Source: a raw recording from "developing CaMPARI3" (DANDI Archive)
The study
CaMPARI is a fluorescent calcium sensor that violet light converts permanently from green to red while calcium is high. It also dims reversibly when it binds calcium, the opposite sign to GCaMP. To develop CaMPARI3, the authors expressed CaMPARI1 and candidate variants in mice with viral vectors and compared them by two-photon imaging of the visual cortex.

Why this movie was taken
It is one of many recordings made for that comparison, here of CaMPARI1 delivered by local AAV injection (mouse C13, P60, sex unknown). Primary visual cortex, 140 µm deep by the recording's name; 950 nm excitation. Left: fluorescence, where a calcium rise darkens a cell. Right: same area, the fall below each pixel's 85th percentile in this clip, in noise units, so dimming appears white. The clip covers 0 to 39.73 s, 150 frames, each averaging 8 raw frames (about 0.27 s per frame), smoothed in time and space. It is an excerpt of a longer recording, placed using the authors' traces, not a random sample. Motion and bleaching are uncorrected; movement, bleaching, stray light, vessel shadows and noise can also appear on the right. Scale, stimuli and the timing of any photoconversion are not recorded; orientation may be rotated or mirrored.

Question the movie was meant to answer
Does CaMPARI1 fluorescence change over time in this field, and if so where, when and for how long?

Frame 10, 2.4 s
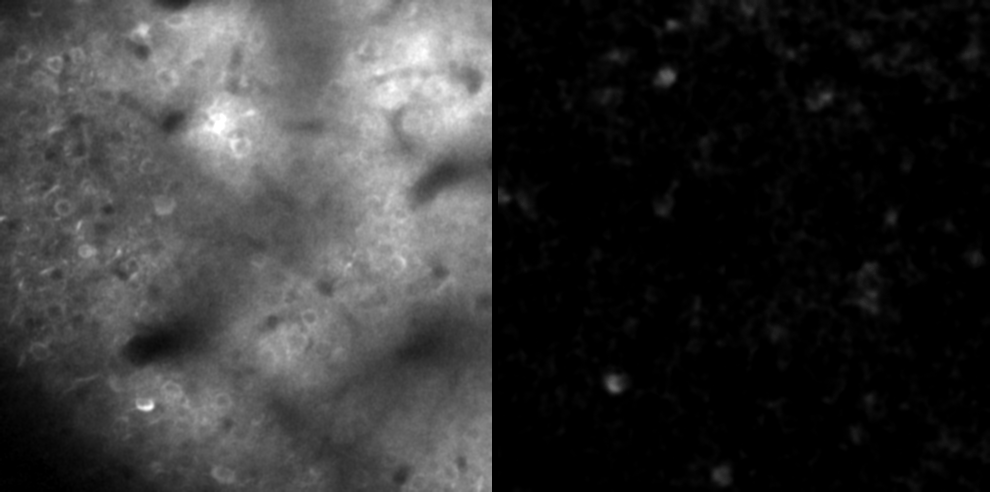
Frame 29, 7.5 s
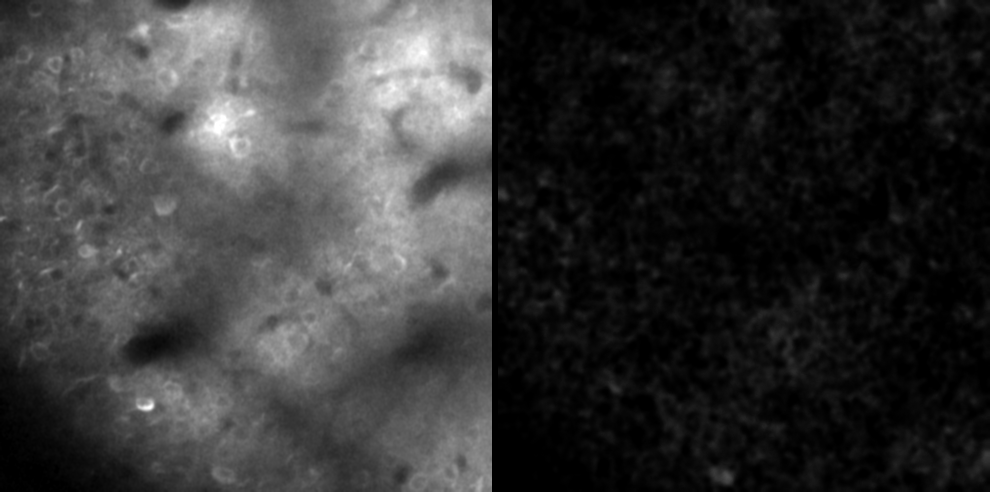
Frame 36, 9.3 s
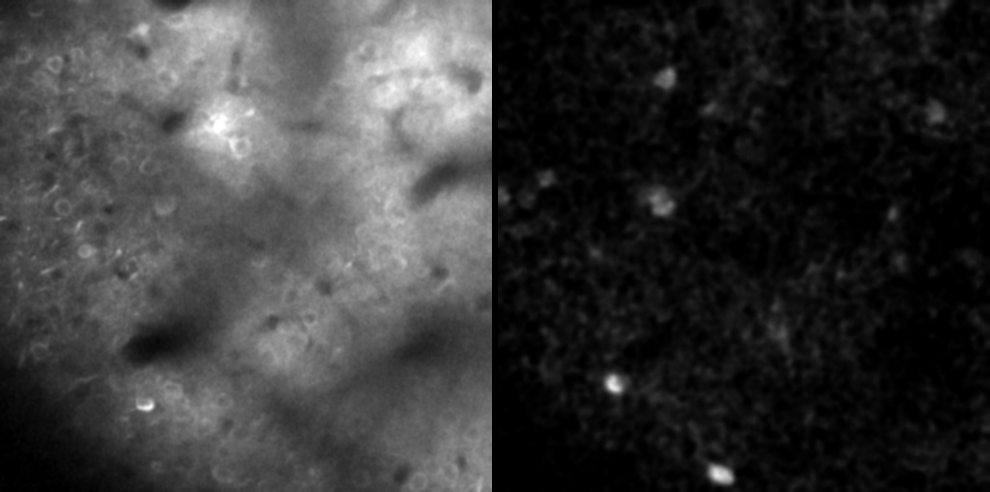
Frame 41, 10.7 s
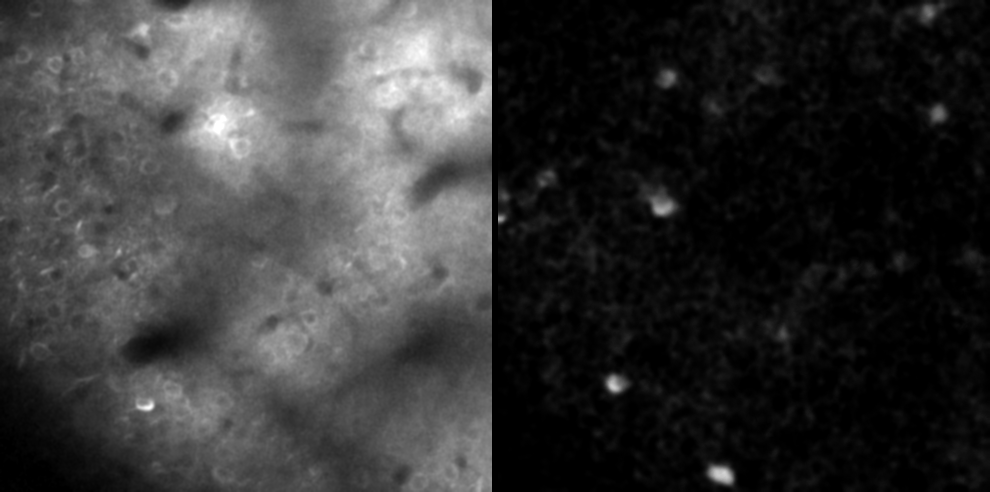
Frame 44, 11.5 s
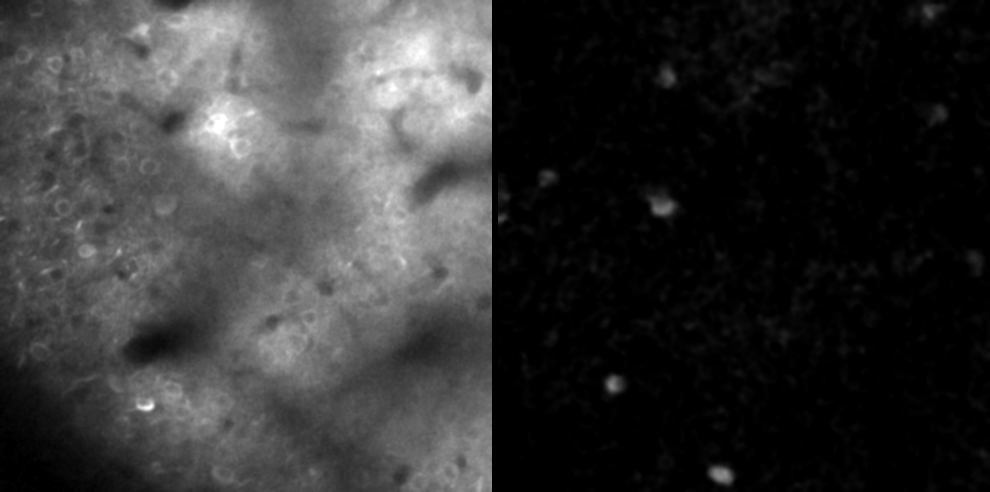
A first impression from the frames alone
One neuron repeatedly loads calcium as the main group recovers. Frames: this ring is dim at 13.6 to 14.7 s, 25.6 to 25.9 s and 37.1 to 38.7 s, and the notes report a weak dip near 2.4 s, each time when the main somata are fading. Its onsets (about 12.8, 24.5 and 36.4 s) follow the field-wide falls by 5 to 6 s. The ring keeps its place and shape and runs against the surrounding recovery, so shared light or sideways movement is a poor explanation. Inference: an offset or blank response, release from inhibition, or rebound firing. If the stimulus lasts 4 s, its rise starts more than a second after the stimulus ends, which is late for a simple offset response.

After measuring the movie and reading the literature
A neuron active seconds after the main response
In one clip of mouse visual cortex, one ringed neuron became strongly active three times, each time about six seconds after the main response that follows a 12-second outside rhythm; why it does so, and whether it lasts beyond this clip, is untested.

What cannot be tested comes first. There is no stimulus record, no full-length trace and no cell-type marker, so the cause of this neuron's timing is open. A search for neurons repeating at a late phase found none in four other movies (0 of 240 candidates; 1 of 60 here), though it has low sensitivity, missing slow responders that are plain to see.

What is seen is firm. One ringed soma dims by 10-15% at 13.9, 25.9 and 37.6 s and by 5% at 2.4 s, against a baseline scatter of 0.6%. The dips have the outline of the cell, persist with or without a surround correction, and are not explained by shifts below 0.2 px. With this sensor, that means calcium rises.

The main response runs on an outside clock. The three steepest field falls in each of five movies, picked without using phase, all land at 8.3-9.4 s modulo 12 s from recording start, 15 of 15, in four subject ids (one uncertain); a sixth movie does not show this. A closely matching study used 4 s gratings with 4 or 8 s of gray. That 4+8 s applies here is inference, and the recording length fits 8 s trials better.

Against that clock, the ring's three strong events begin 5.5-6.2 s after the field response. Random times would agree this well with probability 0.0008, or roughly 0.05 after allowing for choosing among 60 candidates. So a link to the trial is likely, not proven. One other cell, chosen by eye, starts at the same phase in 4 of 4 cycles, mostly weakly.

Several measurements cut against the first reader. The first dip is about 0.7 s late. The ring also dips about 3% off-phase near 33-34 s. Much of the field falls weakly at the late phase, so the ring does not simply oppose its surroundings. Suppression before its activity, needed for release from inhibition or rebound, is not seen. And the clip was placed on a clear dip, so three neat cycles may flatter the regularity.

Delayed offset response and joining a post-stimulus network event remain unseparated; chance keeps about a quarter. The nearest paper opened reports late V1 activity peaking 0.4-2 s after a flash, in virtually all neurons of non-anesthetized mice. What is left as new is one sparse, later case. Averaging this cell over the roughly 26 cycles of the full recording, by direction, then varying grating duration, would settle it.

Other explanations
1. Post-stimulus network event that the ring joins, 35%. For: most tiles fall weakly at these times, and most other cells with an abrupt late fall show it in one cycle only. Against: two of the four field events look like an unlocked one (17.5 s); in other movies lesser falls are scattered in phase.
2. Delayed offset response, release from inhibition or rebound, 30%. For: delay 5.5-6.2 s in 3 of 3 strong events. Against: late for an offset response; no consistent suppression of the ring beforehand (relative change -0.3, +1.6, -3.2%), and the third value is activation, not suppression.
3. Chance alignment of spontaneous transients, 25%. For: 3 strong events, one selected cell, corrected chance only about 0.05, first dip late, off-phase dip, no recurrence in 4 movies. Against: uncorrected chance 0.0008, and a second cell aligned in 4 of 4 cycles, itself selected by eye.
4. A second unrecorded stimulus at half-cycle, 5%. For: about 6 s spacing. Against: no matching late peak in the other four clocked movies.
5. Motion, shared light, bleaching, vasomotion, display processing, under 5%. Against: soma-shaped, present without a surround or percentile baseline. Slow sensor recovery (1.5-2.9 s fits) cannot delay only this cell's onset by 6 s.

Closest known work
Nearest opened: PMC4537103 (passages). Same: activity in mouse V1 after a visual stimulus. Different: flashes, non-anesthetized mice, virtually all neurons, peak 0.4-2.0 s. Left as new: only a later, sparse case, 1 neuron here, and only if it is trial-linked.
PMC9871923 (opened, passages): same sensor, area and imaging; scores only the grating window. 
PMC12369306 (opened, passages): rebound in V1 under isoflurane and chlorprothixene, but after optogenetic interneuron activation. 
PMC6202339 (opened, passages): CaMPARI1 unbinds calcium more slowly than CaMPARI2; about the sensor. 
PMC9722264, PMC5658067 (not opened): slow-wave states in sedated or anesthetized cortex; leads only. 
PMC9072422 (not opened): ON/OFF domains in mouse V1; lead only.

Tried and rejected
Phase-correlation registration returned exactly zero and was replaced by least squares with a positive control. 'Consistent late drop' maps in the other movies gave 1.3-3.2% drops in nearly all cases, too small to read. My first wording, a 'group' of late neurons, is dropped: the automatic repeat test finds 1 of 60, and the 15 late falls of a check are mostly one-cycle events, several simultaneous, so not independent. An 8 s cycle does not fit the falls. Ring suppression during the main response is not shown. Searches for second-delayed grating-offset responses gave no direct match, in titles and abstracts only.

Could handling of the raw data produce it? Averaging 8 frames and 0.40 s smoothing blur onsets by a few tenths of a second, but cannot create 10-15% dips confined to one soma or a 6 s delay. The percentile baseline affects only the right panel; I used the left. Excerpting is the real risk: the clip was placed on the clearest dip and holds three full cycles, so regularity may be overstated.

